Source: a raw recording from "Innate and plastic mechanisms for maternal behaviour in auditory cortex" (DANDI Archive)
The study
The authors image calcium in excitatory or inhibitory neurons of the auditory cortex of female mice while playing pure tones, pup distress calls and tempo-morphed calls. They ask how much cortical sensitivity to pup calls is innate, and how pup experience and oxytocin shape it.

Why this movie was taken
It is one of many unedited recordings, collected to compare mice before and during co-housing with a mother and litter. This C57BL/6 virgin female is at baseline, before co-housing. One grey panel shows excitatory neurons in vivo; a cell brightens as calcium rises with firing. The indicator and scale are not recorded. Prototypical calls (most common interval between syllables) and non-prototypical calls were played; the session name suggests j8a (prototypical) and j1a, j3a (non-prototypical). Sound times are not stored, so no change can be tied to a particular call. The clip lasts 59.14 s, 232 frames about 0.26 s apart, cut from raw frames 272-505 of 1220; its zero is not a stimulus time. Each frame is a 3-frame running mean (0.8 s), lightly smoothed, at fixed contrast, so brief events are blurred. Motion and bleaching are uncorrected; the view may be rotated or mirrored.

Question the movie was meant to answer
Do excitatory neurons in a pup-naive female's auditory cortex change brightness while pup calls are played, and if so which cells and when?

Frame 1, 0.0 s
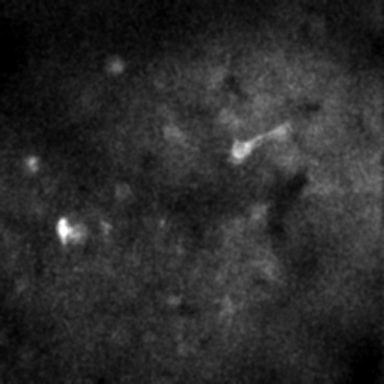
Excitatory neurons of the auditory cortex receive sound-driven input from the thalamus and from neighbouring cortical cells. When one fires, voltage-gated channels let calcium in, and the indicator brightens for longer than the spikes themselves. In other auditory cortex recordings, excitatory firing is sparse and held in check by local inhibition, so most cells should stay dim while a few flare. This baseline session probes how a female without pup experience responds to prototypical calls and calls with altered tempo.

At the opening, only a handful of cells stand out from a diffuse haze, which is probably neuropil, the mesh of labelled dendrites and axons below resolution. One neuron shows a bright soma and a thick process, probably a dendrite, running to a paler swelling that could be a branch point or another cell. Across the field, a very bright compact body abuts a dimmer rounded one; it may be an active cell, or one with high resting calcium or excess indicator. A few fainter rounded profiles are probably other somata. The dark, branching gap beside the process-bearing neuron is probably the shadow of a blood vessel. One frame cannot separate firing from steady expression, so this brightness is only a starting level.

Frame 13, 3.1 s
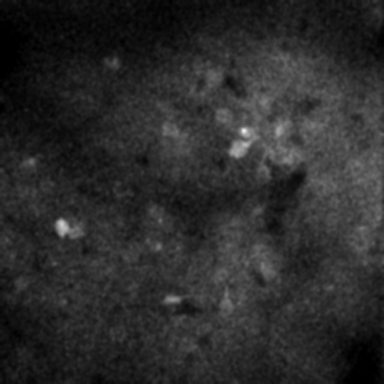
Several widely separated excitatory neurons are probably clearing calcium after firing that preceded the clip. The very bright cell, its abutting neighbour, the far-edge soma and a faint soma beyond the upper field all fade steadily from the start, losing roughly 40 to 55% of their signal above background by 3.1 s. Fading at such similar rates in separate cells suggests earlier activity in all of them, though a common focus drift could contribute.

The brain probably also shifted in depth, as it can when an awake mouse moves. Between 1.5 and 2.0 s the process-bearing neuron loses the middle of its process, while its soma stays bright. A teardrop-shaped profile appears beside the vessel shadow, and an elongated profile below sharpens. Calcium decay would not by itself reveal new outlines together. The swelling at the process's far end persists without the link, favouring a separate cell over a branch point.

Next to that soma, a compact spot emerges by 2.6 s and more than doubles by 3.1 s: either a calcium rise or a structure moving into focus. No clear sound-driven response can be claimed.

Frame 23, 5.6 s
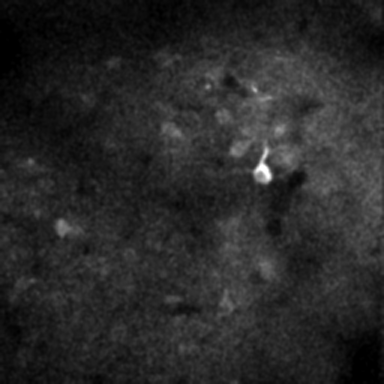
One excitatory neuron beside the vessel shadow probably fires a burst of spikes, the clearest activity so far. At 3.1 s its teardrop-shaped outline is faint. It brightens sharply between 3.8 and 4.4 s, is brightest around 4.9 to 5.1 s, and remains bright at 5.6 s. Soma and thick process, probably the apical dendrite, light up together, as expected if spikes open calcium channels in both; a thinner process also appears to one side. The soma's paler center fits a nucleus that excludes the indicator. Because the vessel shadow and nearby somata hold their places without brightening similarly, a depth shift alone is unlikely.

The first process-bearing neuron and its adjacent spot dim, as does the very bright cell across the field, consistent with calcium clearance, though focus could contribute. Small bright fragments near the upper dark gap at 5.6 s may be active dendrites or newly focused neurites. Whether a call drove the burst is unknown.

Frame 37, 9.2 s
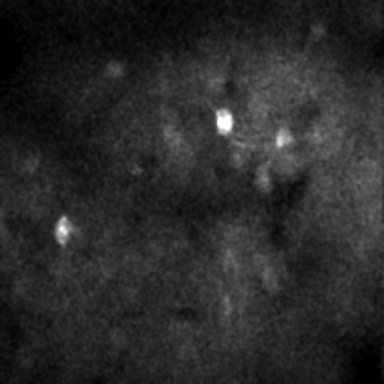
A second excitatory neuron probably fires a strong burst as the first recovers. The teardrop cell dims mostly between 5.6 and 7.9 s, its dendrite fading with its soma, as expected when pumps and exchangers clear calcium after firing stops and the indicator releases what it had bound. Then a soma that had been a faint rounded profile flares between 7.9 and 8.7 s, lighting a thin, curved process that could be a dendrite or an axon. At 8.7 s its neighbours and the vessel shadow remain in place, so this looks like activity rather than a depth shift.

By 9.2 s, the cell near the process's far end and the bright cell across the field also brighten. The tissue is moving, though: several somata smear along the same direction and the teardrop loses its outline, so focus may contribute. Their closeness in time could reflect shared input, but neither a synaptic link nor a call response is shown.

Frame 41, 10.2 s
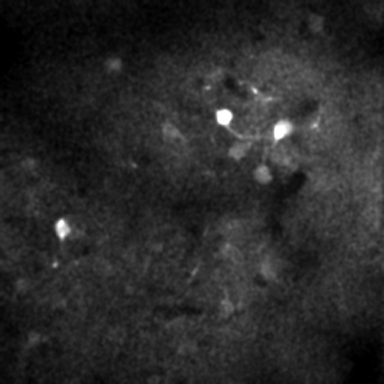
Two more neurons probably join in with bursts of their own, while the neuron that flared earlier stays bright. The second bright neuron, at the far end of the first cell's process, climbs from 9.0 to about 10.0 s, as expected if calcium enters with each spike faster than pumps can remove it. The very bright cell across the field nearly triples between 8.4 and 9.7 s, then begins to fade. Its abutting neighbour stays flat throughout, so refocusing of that patch of tissue cannot easily explain the rise. A faint soma beyond the upper field also brightens and peaks near 9.5 s. Four well-separated cells thus rise within about a second and a half, which could reflect shared input or arousal.

Most of these rises coincide with smeared tissue, so movement may contribute. By 10.0 s the brain has probably settled: somata become round, and the curved process becomes one line from the flared soma toward the second bright cell. Their overlap does not show a synapse. The former teardrop cell regains its outline without flaring. Neurite fragments reappear near the upper dark gap during settling, so focus probably explains much of their return.

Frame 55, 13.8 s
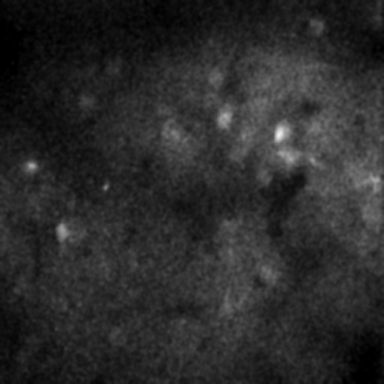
The neurons that flared are now recovering: calcium is probably being pumped out of the cytosol and released from the indicator as firing slows or stops. The second bright neuron starts to fall just after 10.0 s. The flared soma follows between 10.8 and 11.5 s, its curved process fading with it, and both keep falling through 12.5 s along with the very bright cell across the field. The teardrop cell and vessel shadow stay recognisable through 12.5 s, so defocus alone is an unlikely cause.

The compact spot beside the first process-bearing neuron brightens again, nearly doubling between 12.0 and 13.1 s, about 10 s after its first rise near 3 s. Repeated brightening of one small structure could be a cell or dendrite firing, or a return to the same focal depth.

By 13.8 s, the brain has probably shifted in depth. The teardrop nearly disappears while a patch beneath the second bright neuron and a neurite at the field's edge become clearer. The far-edge soma seen at the opening brightens in the same step, so it cannot be counted as a clean response. Nothing here identifies a call response.

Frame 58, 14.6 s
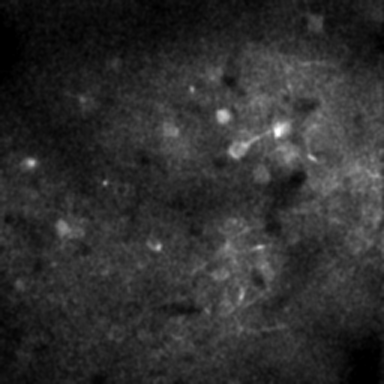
The brain has probably moved back toward its opening depth, so neurons and neurites reappear without needing a shared burst of firing. Between 14.1 and 14.6 s, the first process-bearing neuron emerges from a blur in its original place. Its pale centre fits a nucleus that excludes the indicator, and its thick process again runs to the second bright neuron. Neurites below the vessel shadow, a crescent-shaped profile nearer mid-field and small dark gaps, probably vessels, sharpen along with it. Calcium could brighten neurites but would not sharpen dark gaps. The pale-centred soma's signal remains below its level at 0.0 s and may be largely resting signal, although some firing cannot be excluded.

The second bright neuron held its signal while this process was out of view and stays bright as it returns, so the meeting is probably overlap between two cells rather than a branch point. The far-edge soma peaks near 14.1 to 14.3 s and persists, so a depth shift alone explains its rise less well. No call response can be assigned.

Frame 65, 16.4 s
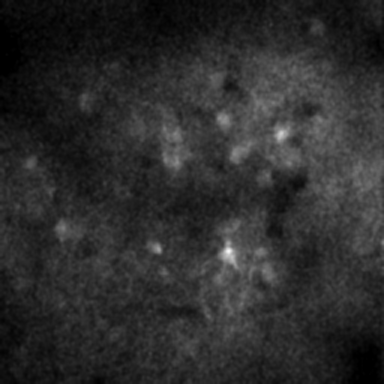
The brain probably shifts in depth again after a steady second, exchanging one set of excitatory neurons for another. The pale-centred soma keeps its thick process until 15.4 s, then loses it by 15.9 s as fine neurites fade elsewhere. In the same step, two ring-shaped somata, probably with indicator-free nuclei, emerge in the mid-upper field, then blur together by 16.4 s. Calcium decay would not reveal new cell outlines. The second bright neuron outlasts the lost link, again favouring overlap between separate cells.

Below the vessel shadow, a star-shaped neuron brightens from 15.9 to 16.4 s, with short processes radiating from its centre, probably a soma with dendrites. It gains far more than its neighbours, so it may be firing, but its rise accompanies the shift and it could simply be a bright cell entering focus. The far-side soma starts dimming before the shift, by 15.4 s, which fits calcium clearance better.

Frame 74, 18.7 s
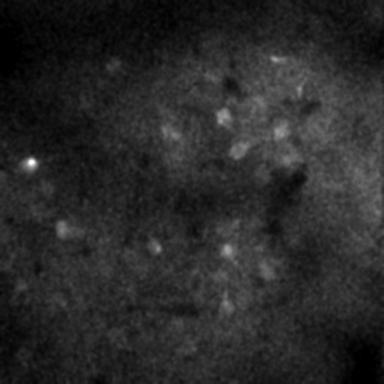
The soma at the field's far edge, the same one that rose briefly near 14 s, probably begins a burst of spikes. It stays faint through 17.9 s, then brightens by 18.4 s and again by 18.7 s, more than doubling its signal. The very bright cell of earlier intervals, now dim, and its abutting neighbour hardly change, and the vessel shadow holds its place. This favours calcium entry over a depth shift and again fits sparse firing, with one cell flaring among quiet neighbours. The rise has not clearly ended, and no call can be linked to it.

The star-shaped neuron goes the other way. Its centre dims between 16.9 and 17.4 s while nearby neurites remain sharp, so calcium clearance is plausible. Its processes then vanish by 17.9 s as fine neurites fade elsewhere, so a small depth shift probably removes them, leaving a compact soma. The pale-centred soma's process is faintly visible again from 16.9 s. New neurite fragments near the upper dark gaps by 18.4 s could be refocused or active dendrites.

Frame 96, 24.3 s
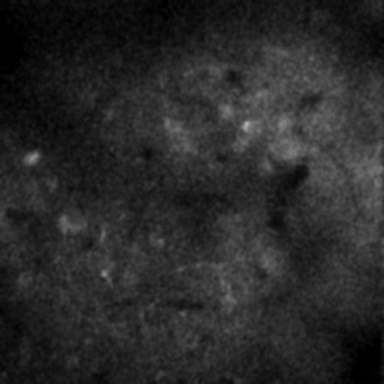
The far-edge neuron's burst probably ends here, and calcium is then cleared over several seconds. Its soma is brightest around 19.5 s and declines steadily, to about half its peak signal by 23.0 s. That slow fall, with the vessel shadow in place, fits pumps and indicator unbinding better than a focus change. The star-shaped neuron's soma keeps dimming and is almost lost by 20.5 s.

The very bright cell of the opening probably fires again. Dim at 20.2 s, it doubles by 21.0 s, then fades back to its starting level by 24.3 s. Its abutting neighbour rises only a little and later. Fine neurites below the vessel shadow sharpen in the same period, so a depth shift could contribute, but the fast rise and slow fall fit calcium.

The compact spot beside the pale-centred soma brightens for a third time, doubling between 22.8 and 23.6 s. Its rises near 2.6, 12.8 and 23.2 s are about 10 s apart, a regularity that random drift would not readily produce. By 24.3 s several somata blur as the brain probably shifts. No call response can be assigned.

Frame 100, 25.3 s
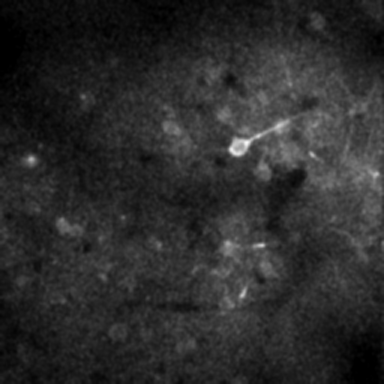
The pale-centred neuron, the process-bearing cell of the opening, probably begins a strong burst while the brain moves back toward an earlier depth. Between 24.3 and 25.3 s its soma more than doubles and its thick process, probably the apical dendrite, lights up; its cytoplasm forms a bright ring around a dim, probably nuclear, center. Some of this is refocusing, because the teardrop cell beside the vessel shadow, faint distant somata and short neurites below the shadow sharpen over the same period, while the long thin neurite disappears. But many of the same neurites were in view near 14.6 s, when this soma was clearly dimmer and was not climbing like this. Added calcium therefore probably explains the excess.

The compact spot beside it fades gradually from 24.8 s, as it would during calcium clearance. Its regular recurrence and slow fade leave refocusing a weaker explanation than before, though still possible.

The dendrite now continues as a thin line past the second bright neuron, strengthening the case for overlap there, and its light may account for that soma's small rise. No call response can be assigned.

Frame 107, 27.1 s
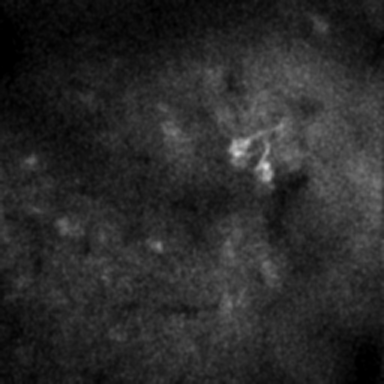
Two neighbouring excitatory neurons probably fire in overlapping bursts. The pale-centred neuron keeps brightening to about 25.9 s, reaching its highest level so far, and dims through 26.9 s as its dendrite's far end is lost, which could be clearance or slow drift. The teardrop neuron beside the vessel shadow fires its second burst after the one near 4 to 5 s. At 25.3 s its soma is already outlined but dim; it then brightens step by step to about 26.4 s, with its process lighting up alongside. A pale center surrounded by bright cytoplasm again fits an indicator-free nucleus. The vessel shadow keeps its edges and nearby dim somata gain little, so calcium entry explains these rises better than refocusing. Neurites below the shadow and at the near edge do fade from 25.6 s, so a slow depth drift probably runs alongside.

The overlapping bursts could reflect shared input, but the crossing processes do not show a synapse.

By 27.1 s both somata look doubled and many cells smear, so the brain is probably moving, and their drop in brightness is not evidence of calcium recovery. No call response can be assigned.

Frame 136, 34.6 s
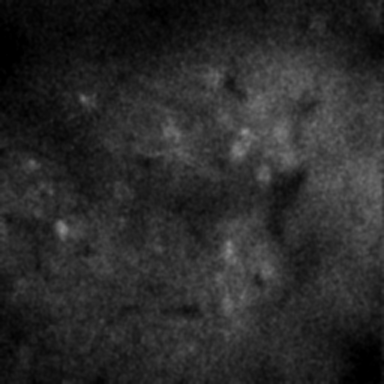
The very bright cell of the opening probably fires another strong burst, then clears its calcium over several seconds. It is faint at 28.4 s, more than triples by 29.7 s with a thin process below its soma, has dimmed markedly by 30.7 s, and then fades slowly to 34.6 s. The abutting soma does not flare, and this fast rise with a slow fall fits a burst better than refocusing, although finer neurites also sharpen at 29.7 s.

The teardrop and pale-centred neurons regain single, bright outlines by 28.4 s, confirming that motion caused their doubling. Both then dim from about 30.7 s beside an unchanged vessel shadow, as expected during calcium clearance.

The compact spot beside the pale-centred neuron brightens for a fourth time, about doubling between 32.5 and 33.5 s and again about 10 s after the last. Repeats at such even spacing suggest something timed drives it, whether firing or a repeated movement. A depth shift probably runs alongside: by 33.3 s the pale-centred neuron loses its process, and at 34.6 s another soma appears on the far side. No call response can be assigned.

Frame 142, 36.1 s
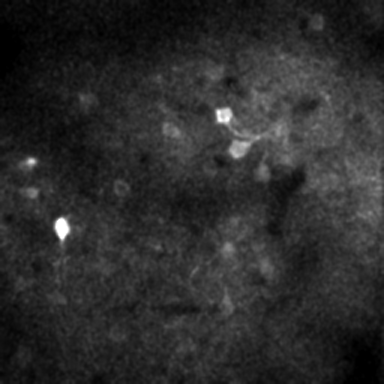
Several excitatory neurons, some far apart, probably fire within about a second of each other. Two somata at the far edge rise first: the one that burst near 19 s brightens from 34.8 s, and its dimmer neighbour, quiet until now, doubles between 34.8 and 35.8 s. The very bright cell climbs from 35.3 s and is intense by 35.8 s, lighting the thin process below it while the abutting soma stays dim. The upper neuron with the curved process, which flared near 8.7 s, emerges by 35.6 s and is still brightening steeply at 36.1 s.

The pale-centred neuron also gains more than half its signal between 34.8 and 35.8 s, then changes little. The brain probably returns toward an earlier depth alongside: that cell regains its process, a ring-shaped soma appears mid-field, and the far-side soma from 34.6 s fades. Its rise may therefore be largely focal, but the late, local climbs of the upper and very bright neurons fit calcium entry better.

Those two also rose close together near 9 s, which could reflect shared input or arousal, but the bright cell flared without the upper one near 29.7 s. No call response can be assigned.

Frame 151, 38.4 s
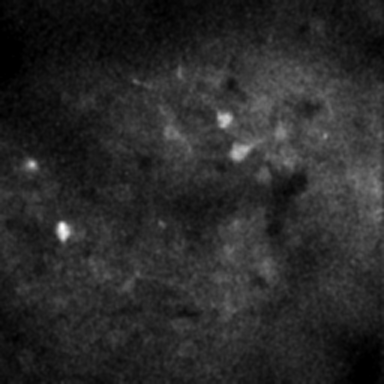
Both bursting neurons pass their peak and begin to recover, probably because firing slows and pumps remove calcium faster than it enters. The neuron with the curved process keeps brightening to about 36.4 to 36.9 s, then its soma dims steadily through 38.4 s. The very bright cell across the field holds its intensity to about 36.9 s and fades more slowly than it rose. That asymmetry fits brief calcium entry followed by slower clearance and indicator unbinding.

The curved process fades between 36.9 and 37.9 s, while the pale-centred neuron's thick dendrite becomes clearer at 37.4 to 37.6 s. This separate behaviour suggests two overlapping cells, though calcium loss and a small change in depth could both contribute.

The brain probably is drifting: the mid-field ring-shaped soma fades, a neurite appears at the edge, and by 38.4 s new neurites sharpen near the upper dark gap as the thick dendrite loses its far end. The far-edge soma's dip and return may therefore be focal. No call response can be assigned.

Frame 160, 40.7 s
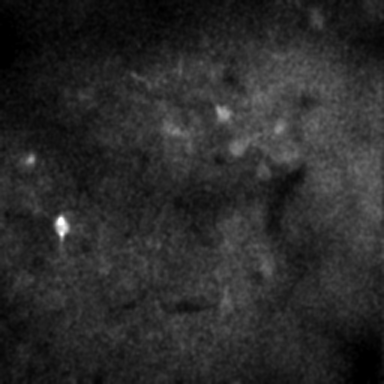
The brain probably shifts in depth again, so the pale-centred neuron's sudden loss of signal is at least partly focal rather than calcium recovery. Its soma and thick dendrite stay bright through 39.9 s, then drop sharply by 40.5 s. In that same step a soma emerges at the upper edge of the field and the thin process below the very bright cell returns. Clearance seen earlier here took seconds, and it would not reveal new structures.

The curved process reappears at 38.9 to 39.2 s, joining the upper bright soma, without a clear rise in that soma. Focus therefore probably contributed to its earlier fading, although calcium clearance may have too. The upper soma then dims only modestly.

The far-edge soma brightens by 38.9 s and fades by 40.5 s, perhaps a short burst, but edge neurites also appear at 38.9 s. The very bright cell stays intense and brightens slightly at the end, so it may still be firing or be better focused. No call response can be assigned.

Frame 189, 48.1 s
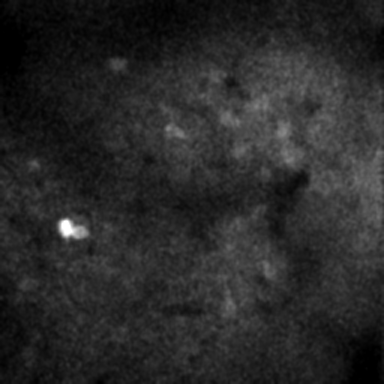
The very bright neuron probably fires again before clearing its previous calcium load, and the soma abutting it then appears to fire its own burst. The first cell brightens between 40.4 and 42.0 s with its lower process, and stays intense through 46.9 s. It may be firing repeatedly, but its signal is clipped at the display limit, hiding finer changes. Its abutting neighbour, quiet during earlier flares, is barely visible at 45.6 s, more than triples by 46.9 s and is clearly dimmer by 48.1 s. A soma beyond the upper field brightens more slowly, peaks about half a second later and then fades too. Focus may contribute to either, but the neighbour's much larger, faster rise and slower fall favour calcium. The closeness of the two abutting cells does not show that one drove the other.

The compact spot near the pale-centred neuron shows at most a weak rise near 43.5 to 44.5 s. Depth shifts continue: neurites, the pale-centred soma and the teardrop sharpen together at 42.0 s, and edge neurites appear at 45.6 s. The far-edge soma dims from 43.3 s, consistent with clearance. No call response can be assigned.

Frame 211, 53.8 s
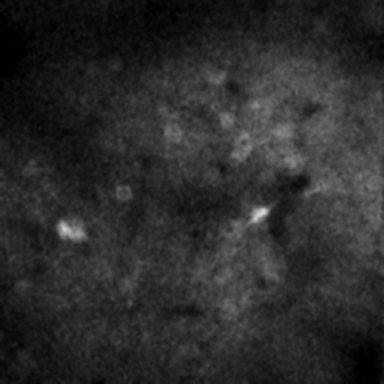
An excitatory neuron beside the lower part of the vessel shadow probably fires a burst at the end of this interval. Its soma is only a faint patch at 52.7 s but has more than doubled by 53.8 s, with thin processes, probably dendrites, leaving both ends. The brain also shifts in depth in that step: two ring-shaped somata and a neurite across the shadow emerge together, so focus may contribute. This soma gains far more than they do, which favours calcium entry. It lies between the places of the teardrop and star-shaped neurons and matches neither, so it is a separate cell.

The soma abutting the very bright neuron fades through 49.9 s, doubles again by 50.9 s and stays brighter through 52.7 s. Scattered neurite segments appear at 50.9 s but vanish by 52.0 s, so a brief depth shift probably explains them, while the longer-lasting soma signal fits renewed firing. Both abutting cells dim by 53.8 s, consistent with calcium clearance or that final shift. No call response can be assigned.

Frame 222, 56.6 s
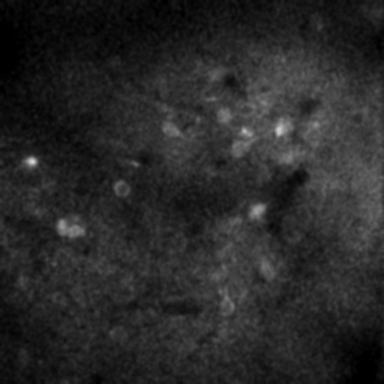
Several excitatory structures probably become active in sequence, each flaring while most neighbours stay dim. The compact spot against the pale-centred neuron's ring-shaped soma brightens again by 54.3 s, peaks near 54.5 to 54.8 s and fades through 56.1 s. This is its largest rise and the sixth step in a rhythm of about 10 s that was weak near 44 s. A quick rise and slower fall beside a soma that barely changes fits calcium entry and clearance. The spot may be a small soma, a cell's cap or a dendrite in cross-section. The regular timing suggests a timed trigger, but a sound or a repeated movement could provide it. The second bright neuron then brightens between 55.6 and 56.3 s and is still raised at 56.6 s, also probably from spikes.

The soma beside the vessel shadow dims gradually, as expected during clearance; its processes thin early, so focus may contribute. The very bright neuron and its abutting neighbour also dim.

The far-edge soma flares by 56.6 s, probably firing again. However, ring-shaped somata and neurite fragments sharpen in that step, so a depth shift may add to its rise. No call response can be assigned.

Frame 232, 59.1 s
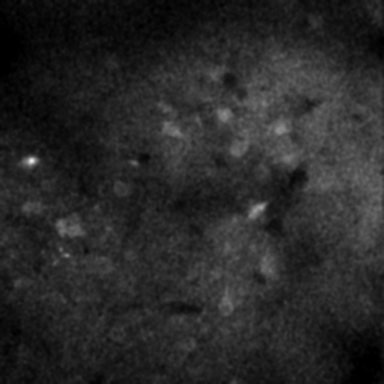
The excitatory neuron beside the vessel shadow probably fires again as the clip ends. Its soma fades from 56.6 to 57.9 s, stays low at 58.4 s, then brightens by 59.1 s into a spindle with tapered ends, probably the bases of dendrites. The bright soma in the upper field keeps dimming meanwhile, favouring local calcium entry, although the changed outline suggests that focus also contributes.

The upper soma's slow decline and the loss of the compact spot beside its neighbour fit calcium clearance. Neurite fragments near the upper dark gap brighten at 57.1 to 57.3 s, then fade; they could be active dendrites or pass briefly through focus. The brain probably moves at 57.9 s, when many outlines blur, so the far-edge soma's dip and return need not be a new burst.

Puncta below the very bright neuron appear from 58.6 s as the mid-field ring-shaped soma fades, consistent with another depth shift. Individual cells change brightness across the clip, but without sound times none can be called pup-call responsive.

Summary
Excitatory neurons in auditory cortex take in calcium when they spike, then clear it over seconds, so each burst appears as a fast brightening and a slower fade. In this pup-naive female, a few neurons flared at a time while most stayed dim. That fits sparse firing known from awake rat auditory cortex, where a sound strongly drives fewer than 5% of neurons at any instant [PMC2214813], although dim cells may also fire weakly.

The teardrop neuron probably fired near 4–5 s and 26 s. The pale-centred neuron, which is the process-bearing cell of the opening, peaked near 25.9 s. The upper neuron flared near 8.7 s and 36 s, the second bright neuron near 10 s, and the far-edge neuron near 19 s. The very bright neuron flared near 9.7, 21, 29.7 and 36 s and stayed intense at 42–47 s. Its abutting neighbour rose near 46.8 and 51 s. A separate soma beside the vessel shadow rose near 53.8 s.

The brain also shifted repeatedly in depth, for example near 14, 16, 25 and 40 s.

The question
Partly. Some excitatory neurons change brightness, probably through calcium entry. The best cases are the teardrop (3.8–5.1 s), the upper neuron (7.9–8.7 s), the far-edge neuron (18.4–23.3 s) and the very bright neuron (28.4–30.7 s), each gaining far more than its neighbours. The very bright neuron's range shows in the frames above: intense at 0.0 and 38.4 s, dim at 25.3 s.

One structure looks timed. The compact spot beside the pale-centred neuron brightens near 3, 13, 23, 33, 44 (weakly) and 54 s, every 40 frames or about 10.2 s. In another baseline recording of the same field it keeps the same period and the same place in the raw frame count. Sound trials on a fixed schedule would explain this, but so would movement triggered by each trial. Without sound times, whether pup calls caused any change stays unanswered. Changes during depth shifts (13.8, 40.5 s) are not reliable responses.

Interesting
1. The spot's rhythm probably marks a trial cycle, and the surrounding haze tends to brighten with it. Confidence in the rhythm is high; that it is a sound response is a guess. Sounds can trigger small body twitches in mice [PMC13326863]. Logged sound times, face and body video and a calcium-insensitive reference label would separate evoked calcium from movement.

2. The upper and very bright neurons rose within a second or so of each other near 9 and 36 s, together with other distant cells. Shared input or arousal could do this; locomotion also raises ongoing activity in auditory cortex [PMC10499203]. Confidence is low: motion accompanied both events, and the bright cell flared without the upper one near 21 and 29.7 s. Motion-corrected correlations over all 1220 frames against time-shifted controls would test it.

3. The very bright neuron flared repeatedly while its abutting neighbour stayed dim, and the neighbour later fired separately. Adjacent neurons may have different inputs or excitability. Confidence that they behave separately is fairly high; the cause is a guess. Patch recording from both during playback would test it.

